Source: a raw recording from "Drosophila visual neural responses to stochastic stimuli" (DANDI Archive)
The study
The authors alter ion channel expression in single cell types of the fly's motion-detection circuit and ask how the timing of those inputs sets the speed tuning of motion detection. T4 (light edges) and T5 (dark edges) are direction-selective; T4 is excited by Mi1 and Tm3 and inhibited by Mi4 and CT1.

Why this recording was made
It is one of many flies of several genotypes, including genetic controls. In this living female, the potassium channel slowpoke is overexpressed in Mi1, while GCaMP6f in T4 and T5 (brighter when calcium rises) is imaged in the optic lobe, with 930 nm excitation. Left: fluorescence, fixed contrast. Right: dF/F against each pixel's 25th percentile in the clip, black -32.6% to white +398.9%, dim pixels damped. The clip covers 0 to 59.69 s, the first 780 of 12762 raw frames, averaged in fours (about 0.31 s per frame, taking 13 Hz as correct), so faster events are blurred. Frames seem already motion-corrected, which can leave black margins and jumps; bleaching is uncorrected. The session included isolated bars, but the stimulus during this clip is not stored. Horizontal stripes or uniform flicker are probably stray stimulus light. Scale is not recorded. The clip was not chosen for its content and may be uneventful.
Question for this movie: does T4/T5 calcium signal change during this minute, and if so where, when and for how long?

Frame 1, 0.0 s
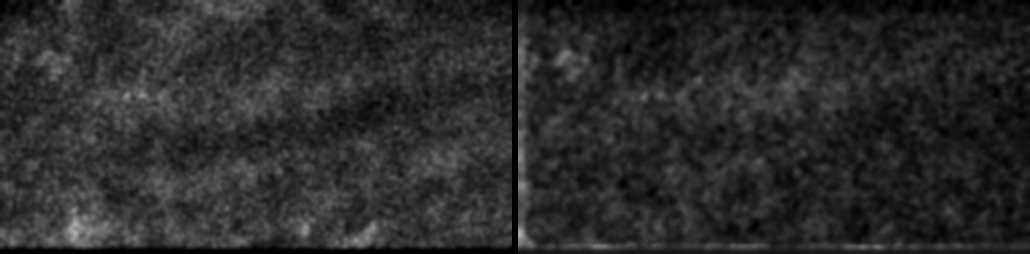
T4 and T5 neurons, the fly's first strongly direction-selective cells, fill this patch of optic lobe with GCaMP6f, and at the start their calcium signal sits modestly above the clip's resting level. Baseline fluorescence is dim and grainy, forming broad oblique bands separated by a darker strip. These are probably layers of densely packed neurites, perhaps axon terminals in the lobula plate, where other work shows four layers each tuned to one direction of motion [PMC5582866], but the frame alone cannot confirm this.

A T4 cell compares light signals from neighbouring points in the eye: Mi1 and Tm3 excite it, Mi4 and CT1 inhibit it, and their relative timing sets which direction and speed drive it best. T5 does the equivalent for dark edges using other inputs. Here Mi1 carries extra slowpoke, a calcium-activated potassium channel, which probably alters the time course of Mi1's excitation of T4. Calcium in T4/T5 is the downstream readout.

In dF/F much of the neuropil is only slightly raised, with a faint patch near one end and a haze along the upper band at roughly 60%. Either could be slight activity, less bleaching at the start, or noise. The bright rims are probably motion-correction edges. No stimulus response can be identified yet.

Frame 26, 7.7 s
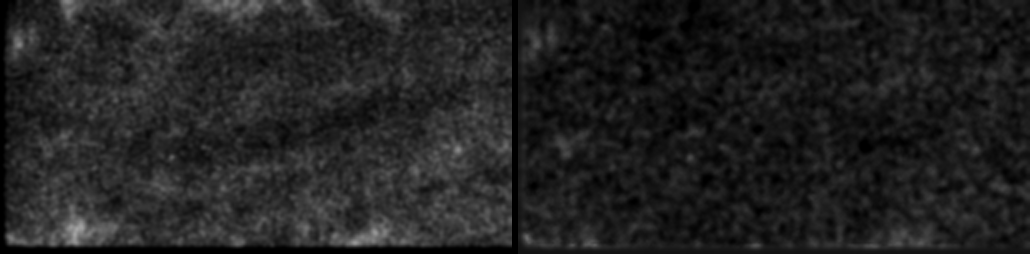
T4/T5 calcium settles to a low, steady level: the haze along the upper neurite band falls from about 60% to a few percent by 1.2 s, and that band stays near baseline through 7.7 s. A fall within about a second could be GCaMP6f decaying after brief activity. Two other flies of the study show a similar early fall in their first second or two, so it probably follows the start of scanning or of the display rather than chance activity in this fly. The tissue hardly changes position over the interval, so sideways movement is an unlikely cause, though a small focus change is not excluded.

A small patch of neurites at one end, raised at the start, is faintly raised again at 5.2 s and gone by 6.5 s. By 7.7 s a different spot close by, at the edge, is slightly brighter. These may be brief, local calcium rises in a few T4 or T5 processes, but they are weak and neurites shifting into view could look the same. No layer-wide response appears, so nothing yet shows how the altered Mi1 input affects T4.

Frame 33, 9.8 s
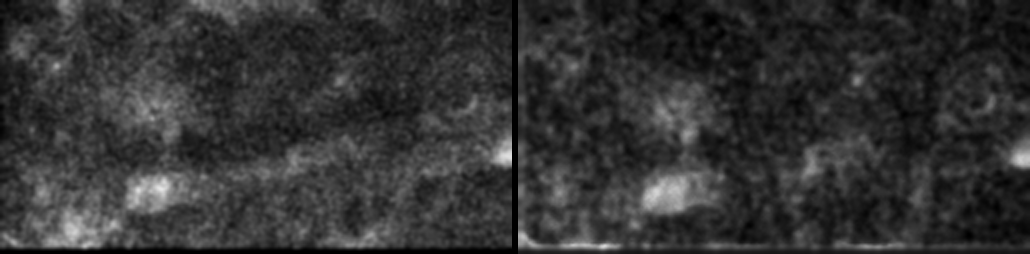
A local group of T4 or T5 neurites now shows the first convincing calcium rise. In the lower band, beside the dark strip, a compact patch is barely visible at 8.3 s, clear at 8.6 s, and keeps brightening in nearly the same place to about 250% dF/F at 9.8 s. A second patch in this band, at the far edge of the field, appears by 8.9 s, sags a little, and is stronger at 9.8 s, while the border between them rises weakly.

GCaMP6f rises faster than this, so a climb lasting over a second suggests continued or repeated drive rather than one brief input. In three other flies of the study, T4/T5 activity also begins between about 8 and 10 s of their clips, so a shared visual stimulus is a likelier cause than spontaneous firing. Because these terminals map visual space, such a stimulus reaching several places in the eye could explain separate active patches.

At 9.8 s a diffuse patch also appears across the strip, with a faint ring-shaped profile elsewhere; both are weaker and less certain. The effect of Mi1 slowpoke cannot be read from this one fly.

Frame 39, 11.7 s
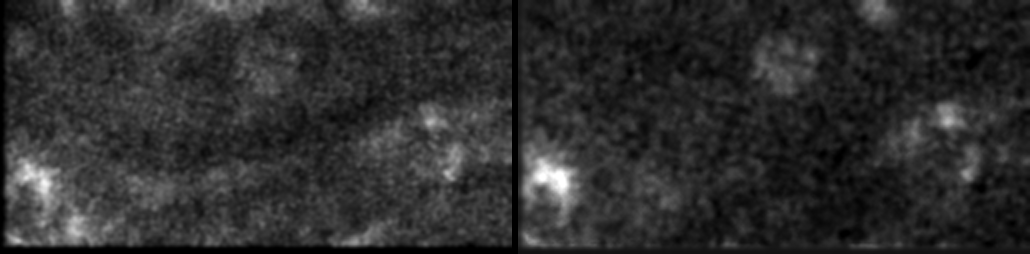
T4/T5 activity now passes among separate groups of neurites, each active for only a second or a few. The lower-band patch peaks at 10.2 s near 350% dF/F, then fades to about a fifth of that by 11.4 s, a calcium rise of about 3 s in all. The fall of about a second suggests drive to those cells stopped and GCaMP6f decayed.

The patch across the strip, which I had called uncertain, persists until about 11.1 s and is clearest at 10.5-10.8 s, so it is probably real. It peaks slightly later than its partner, with a bright spot between them, perhaps processes serving the same visual columns in neighbouring layers.

Meanwhile neurites toward the far end become active from 10.2 s, and a rounded patch gathers in the upper band by 11.4 s. At 11.7 s a strong rise appears within one frame at the near edge, while nearby resting landmarks barely move, favouring calcium over displacement. The order is no simple sweep, so a moving bar cannot be inferred.

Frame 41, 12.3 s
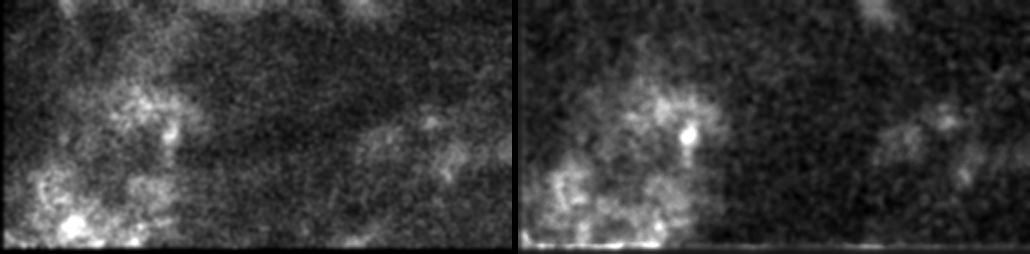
A whole neighbourhood of T4/T5 neurites near one end of the field is now active, while the middle of the tissue stays at rest. From the near-edge group, still strong at 12.0 s, raised calcium extends inward along the lower band and weakly into the upper band. By 12.3 s the near-edge group is fading, but the upper-band neurites brighten strongly, and a compact spot with a short tail, perhaps a varicosity on one process, appears beside the dark strip. Landmarks elsewhere barely move, so calcium is the likelier cause, although the bright lower rim is probably edge motion.

Recruitment within about 0.6 s on both sides of the strip suggests shared local drive to neighbouring visual columns, reaching more than one layer if these bands are layers. A local light or dark change could do this, as could spontaneous activity; two steps cannot establish a moving stimulus.

The rounded upper-band patch was brief, nearly gone by 12.0 s, while the far-end group persists, weaker.

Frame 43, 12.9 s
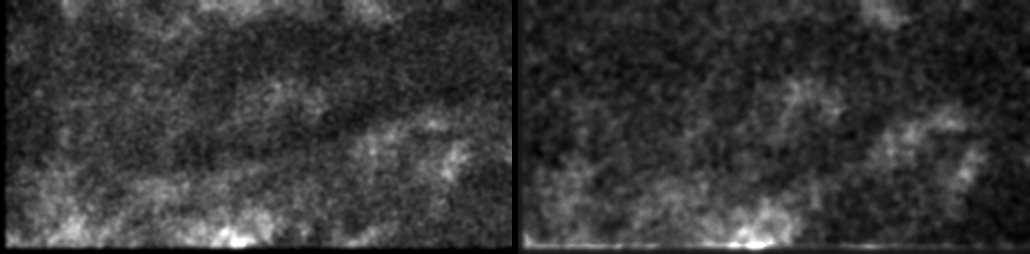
T4/T5 activity is moving along the tissue: the near-end neurites fall quiet as groups closer to the middle switch on. In the lower band, the strongest calcium shifts inward along the border at 12.6 s and further by 12.9 s. In the upper band, the bright patch fades sharply by 12.6 s, and a weaker one appears nearer the middle at 12.9 s. The far-end group stays in place, so tissue displacement cannot explain this shift.

Parallel progress on both sides of the strip suggests that neighbouring visual columns are being driven in turn. This makes a moving edge or bar more plausible than it was at 12.3 s, though a spontaneous wave or a sequence of local stimuli remains possible.

The bright spot dims too, and at 12.6 s a thin neurite shows below it, crossing toward the lower band. This supports a varicosity on one process, perhaps linking the layers. The far-end group, active since about 10 s, strengthens into an arc, so it is probably driven separately.

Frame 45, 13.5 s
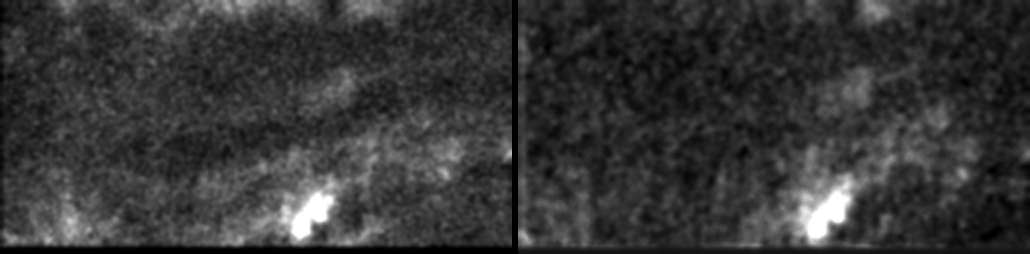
The travelling T4/T5 response continues inward and becomes much stronger in the lower band: a broad group of neurites peaks at 13.2 s, then narrows by 13.5 s to a compact, oblique group farther toward the middle, near the top of the dF/F range. The neurites active at 12.9 s are largely quiet by then, so each site is probably driven only briefly before GCaMP6f decays. A weaker patch in the upper band advances the same way, while bright landmarks at the near end and upper margin stay put, ruling out simple tissue drift.

Steady progress over several steps strengthens the case for a bar or edge crossing neighbouring visual columns, though a spontaneous wave remains possible. If the bands are layers with different preferred directions, their unequal strength could reflect direction selectivity, but unequal labelling or focus could also explain it.

The far-end arc weakens and becomes diffuse before the strong activity reaches it, consistent with separate drive ending.

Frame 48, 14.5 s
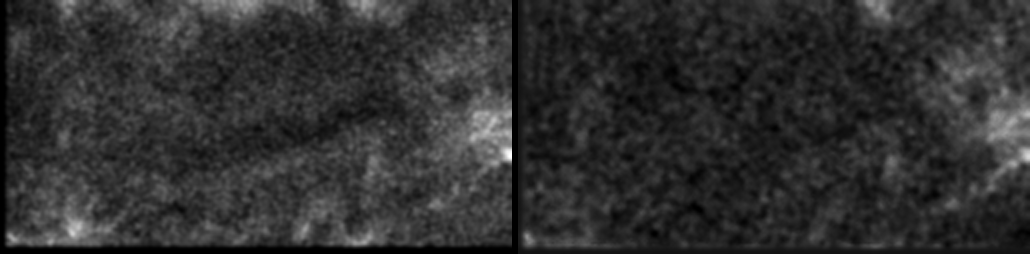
The travelling T4/T5 response has reached the far end of the field, leaving the middle quiet behind it. By 13.8 s the compact lower-band group has dimmed sharply into two spots, while a weaker patch rises farther along the same band. By 14.2 s the spots are almost gone, and a faint rise appears in far-end neurites on both sides of the dark strip. These strengthen by 14.5 s, most strongly at the far edge.

The compact group falls from about 360% to about 60% dF/F in roughly 0.6 s. This is compatible with GCaMP6f decay after drive ends abruptly, so each site is probably excited only briefly.

Ordered progress from near edge to far edge in about 3 s best fits a bar or edge crossing successive visual columns. Three other flies of the study, two of them genetic controls, show an ordered passage at the same time in their clips, so a shared stimulus explains it far better than a spontaneous wave. The far-end neurites were active earlier, so this looks like a second activation. The thin line along the tissue's lower border may be an active process or partly edge motion.

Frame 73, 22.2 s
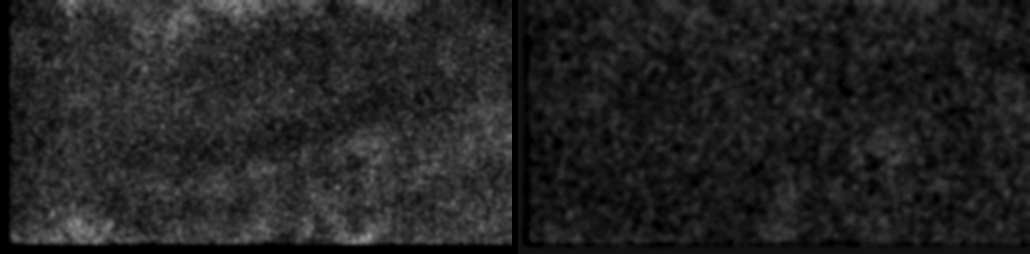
After the ordered passage, T4/T5 activity breaks into separate local events and then subsides to near baseline. The far-end neurites lose about half their calcium by 15.7 s. From 16.0 s a compact group at the lower border, where the passage had been strongest, is active again. By 16.9 s a pair of patches flanking the dark strip toward the near end has joined it, linked by a bright spot. The upper patch peaks at 17.2-17.5 s and persists at 18.5 s after its lower partner has faded, much like the pairing near 10 s, which supports linked or commonly driven processes on the two sides of the strip.

One upright neurite group in the lower band stays modestly raised after the passage, is clear at 18.5 s, peaks around 19.7 s, and weakens by 20.9 s. About seven seconds of raised signal is far longer than one brief GCaMP6f transient, suggesting sustained or repeated drive.

Simultaneous distant groups do not fit a single bar crossing the field; several local stimuli or spontaneous activity are likelier here. By 22.2 s only faint lower-band traces remain.

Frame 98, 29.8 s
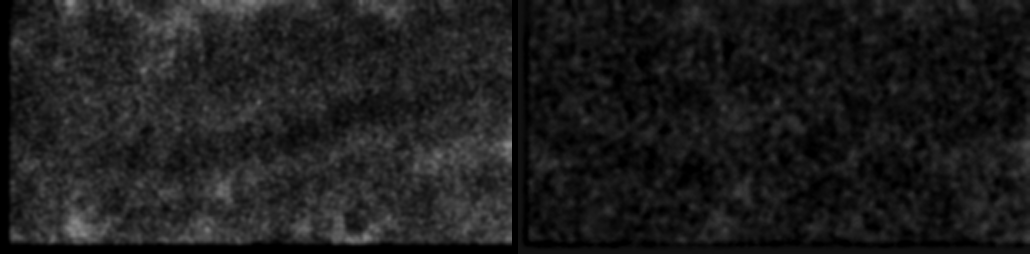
T4/T5 neurons produce a second ordered sweep along the lower band, running the same way as the 12-14 s passage. Weak patchy activity near the lower border at 23.1-23.4 s fades by 23.7 s. At 24.0 s a group lights up at the near edge; calcium then shifts to neurites at the lower border by 24.6 s, a broad group with a small hot spot farther in at 25.2 s, an elongated oblique group by 25.8 s, and the far edge at 26.5 s. Each site peaks for only a frame or two, at about 150-230% dF/F, then fades behind the front, so successive visual columns are probably driven in turn.

The crossing takes about 2.5 s and keeps to the outer part of the lower band, away from the dark strip, as the first passage did. Three other flies of the study, two of them genetic controls, show an ordered passage at the same time in their clips, which points to a moving bar or edge rather than a spontaneous wave. The upper band shows only weak haze; direction preference, focus or labelling could explain this imbalance.

Only faint patches follow, near the far end by 28.6 s, and by 29.8 s calcium is near baseline.

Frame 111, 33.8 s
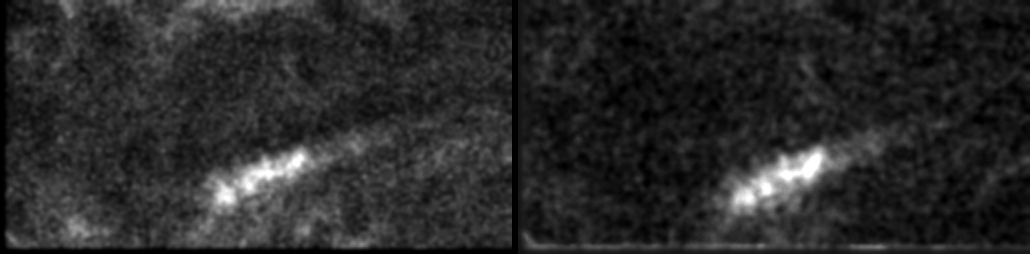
After about two seconds of quiet, T4/T5 neurons produce a third ordered response, and it runs the opposite way to the first two, starting from the end where they finished. Calcium is near baseline through 32.0 s. By 32.6 s neurites at that end brighten, more in the upper band than the lower. At 33.2 s a broad, patchy group farther in is active on both sides of the dark strip. By 33.8 s activity is concentrated in a beaded oblique row of lower-band neurites along the strip, near the top of the dF/F range, while the first sites have largely faded. The opposite end's resting landmarks stay put, so displacement cannot explain this.

Successive visual columns are probably driven briefly in turn by a bar or edge now moving in reverse. The beads may be neighbouring terminals or varicosities excited almost together. The active row lies beside the dark strip, whereas the earlier sweeps ran along the band's outer border. In the lobula plate, adjacent layers hold T4/T5 terminals with opposite preferred directions [PMC5582866], so the lower band may contain two such sublayers, though focus or labelling could contribute. Only a faint trace remains in the upper band.

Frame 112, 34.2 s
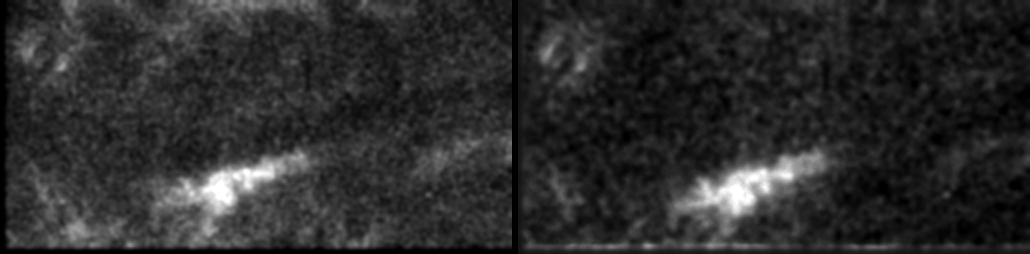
The T4/T5 response keeps advancing along the lower band. At 33.8 s calcium was near the top of the range along the whole beaded row. By 34.2 s the trailing neurites have dimmed to about half, while those in the leading half have intensified and merged, and weaker activity extends to sites farther along that were near rest. A short branch of signal also reaches away from the dark strip, deeper into the band. The trailing neurites are only partly dimmed, so the active stretch is long, probably because GCaMP6f decays more slowly than drive passes from column to column.

This continuation again fits a bar or edge driving successive visual columns. The upper band alongside stays near baseline, so the lower-band bias persists.

Well ahead, at the end the response is approaching, a ring-like pair of streaks in the upper band and faint lower-band streaks brighten together. They could be separately driven neurites, but a small tissue or focus shift could also reveal them.

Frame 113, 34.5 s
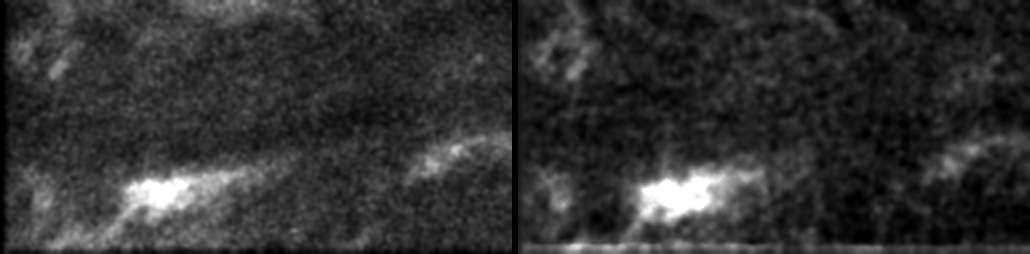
The T4/T5 response takes another step along the lower band and becomes broader and stronger at its front. By 34.5 s the neurites in the trailing half of the row have dropped to a faint tail, while the leading group, weak at 34.2 s, now reaches the top of the dF/F range, so its true peak is hidden. Drive is probably passing to the next visual columns as GCaMP6f decays behind it, as expected from a moving bar or edge. The upper band alongside stays near baseline.

From the front, a thin process now runs obliquely to the tissue's lower border, perhaps an axon or neurite of the active cells.

Behind the sweep, an arc of lower-band neurites at the end where it began brightens, possibly a second activation. Ahead, the ring-like streaks persist but change shape, and a nearby lower-band patch strengthens. A small tissue or focus shift may contribute to these weaker changes.

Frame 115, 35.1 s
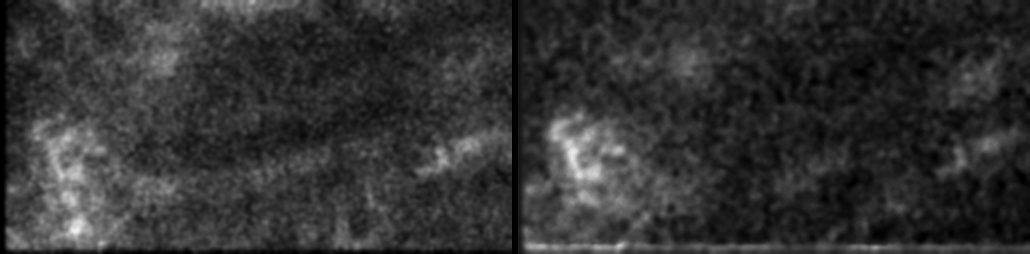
The third T4/T5 sweep reaches the end of the lower band. The leading group, saturated at 34.5 s, is dimmer by 34.8 s as its strongest calcium shifts ahead, and has largely faded by 35.1 s. By then a patchy cluster at that end is active, extending toward the tissue's lower border. The resting upper-margin landmark barely moves, so tissue drift is unlikely to explain this handover. The fall within about 0.6 s again suggests brief drive followed by GCaMP6f decay. Three other flies of the study sweep at this time too, so a bar or edge seen by all of them fits better than a spontaneous wave.

At the starting end, the lower-band arc peaks at 34.8 s alongside a diffuse upper-band patch, and both weaken by 35.1 s. This supports a real second activation, probably driven separately and perhaps shared by matching columns in two layers.

The ring-like streaks have largely faded by 34.8 s, so brief activity or a focus shift remains possible there.

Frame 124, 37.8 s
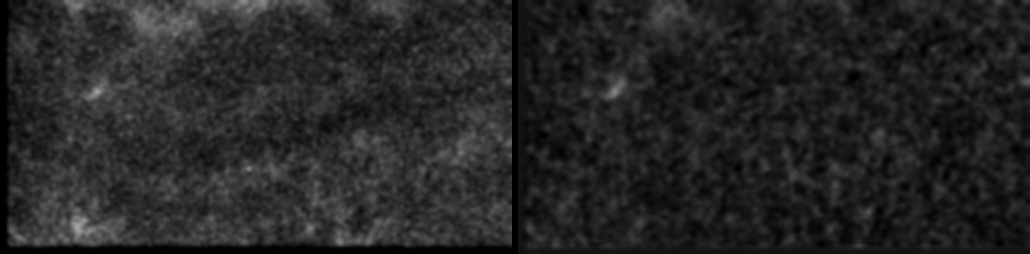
The third T4/T5 sweep ends, and calcium falls close to baseline across most of the tissue. The cluster it reached last is weaker by 35.7 s, about half its peak at 36.0 s and essentially gone by 37.2 s. No further group follows it, so drive has probably left the columns in this field, with GCaMP6f decaying behind it.

The lower-band arc where the sweep began also fades by 36.0 s, then brightens weakly at 36.3 s and is nearly gone by 37.2 s. That could be a small reactivation, but a brief focus shift could look the same.

One tiny spot in the upper band behaves differently. It is faint at 35.7 s, clear by 36.0 s, brightest from about 36.6 s and still raised at 37.8 s. This is probably a single varicosity or short process, held active by sustained or repeated input while its neighbours rest. A bright process drifting into focus is the main alternative.

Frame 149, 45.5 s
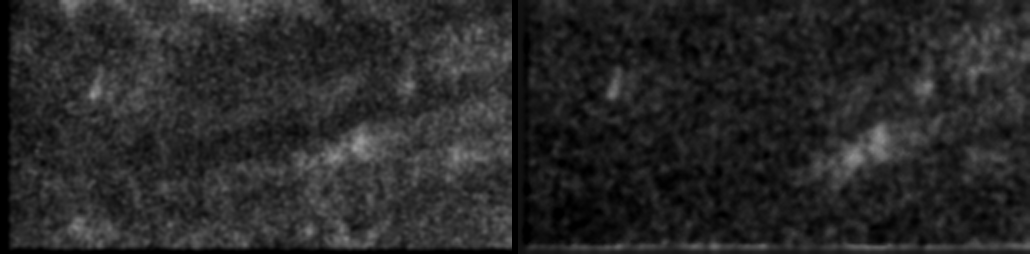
T4/T5 neurons stay mostly quiet for about seven seconds, then a new response begins. Upper-band neurites at the edge of the field lead it, rising at 44.9 s and peaking there at 45.2 s; by 45.5 s an oblique group of lower-band neurites along the strip is active, with a smaller upper-band spot and diffuse calcium toward that end. Landmarks at the opposite end hold their place, so whole-tissue drift is unlikely. The upper-band edge also led the previous sweep, at 32.6 s, so a fourth sweep entering from the same end is likely.

The isolated upper-band process behaves independently: it is nearly gone at 40.3 s, weakly back by 41.5 s, strong again at 44.0-44.3 s, and persists at 45.5 s. At 43.1 s a more diffuse patch beside it lights up instead, perhaps a neighbouring neurite. Return to the same site supports a process with repeated input, though its changing shape leaves focus shifts possible. Lower-band haze at 39.1 and 43.1 s is too weak to call activity.

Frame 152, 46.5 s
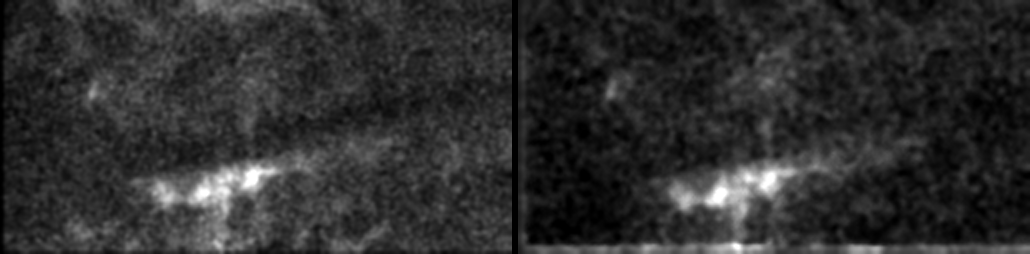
The T4/T5 response that began at about 45 s is now a fourth ordered sweep, running along the lower band beside the dark strip in the same direction as the third. By 45.8 s the active group has lengthened both ways along the dark strip into a continuous row. At 46.2 s calcium concentrates at its leading end, and by 46.5 s it has moved into several hot spots farther along, near the top of the dF/F range, while the first row fades to a faint tail. Successive visual columns are probably driven in turn as GCaMP6f decays behind. Other flies of the study, controls included, sweep at this time too, so a bar or edge is a better explanation than a spontaneous wave.

An upright process reaching toward the tissue's lower border becomes active at 46.2 s, before the strongest activity arrives around it, and stays in place. It is probably a neurite of these cells.

The upper band responds more weakly: a patch near the starting end peaks at 45.8 s and has largely faded by 46.5 s, as a faint one rises farther along. This suggests shared retinotopic drive with unequal strength between bands. The isolated upper-band process stays raised throughout, apparently independent of the sweep.

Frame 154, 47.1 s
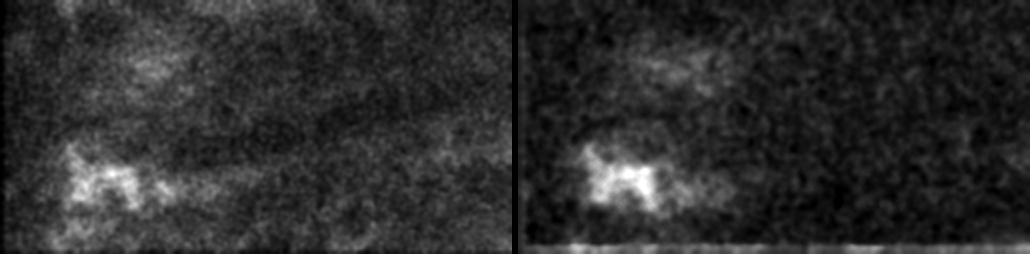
The fourth T4/T5 sweep runs on to the far part of the lower band, as each set of neurites hands over to the next within about 0.3 s. At 46.8 s the strongest calcium sits in two compact, saturated spots ahead of the 46.5 s row, which has shrunk to a tapering tail. By 47.1 s those spots are giving way to a broader, arch-shaped cluster farther on. The spots are probably clusters of neighbouring terminals, driven in turn while GCaMP6f decays behind them. The upper-margin landmark shifts only slightly, so drift cannot explain this, and a moving bar or edge remains the best fit.

The upright process is near baseline by 46.8 s, so its activity was as brief as its neighbours'. The upper band is almost quiet then, but a diffuse patch rises by 47.1 s roughly alongside the lower-band front, again weaker.

The isolated upper-band process fades by 46.8 s, before that patch appears; its input may have ended, or it may have slipped out of focus.

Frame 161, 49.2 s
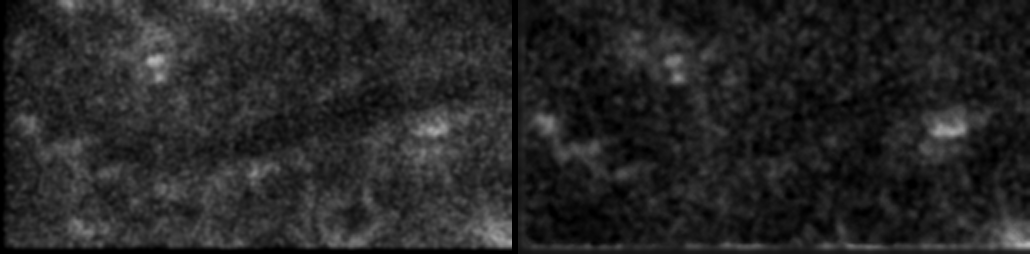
The fourth T4/T5 sweep leaves the lower band, and calcium then returns at the end where the sweep began. By 47.4 s the arch-shaped cluster has dimmed into a ring of neurites with a new spot at the far edge. By 47.7 s the ring is almost gone while the edge spot remains, so the last columns in view were probably driven just before the stimulus, if it is a bar or edge, left the field. Only faint, flickering traces persist there.

The upper-band patch peaks at 47.4 s, slightly after its lower-band partner, and fades by 47.7 s. A pair of small spots within it stays weakly raised and brightens at 49.2 s. The pair lies well away from the isolated process active at 44-46 s, so it is probably a different set of terminals, left active after the sweep passed; focus shifts could contribute.

At the starting end, a compact lower-band group appears at 48.0 s and holds through 49.2 s, joined by 48.6 s by neurites near the lower border. Lasting over a second in place, this suggests sustained or repeated drive rather than another sweep so far. The third sweep also had local reactivation there as it ended.

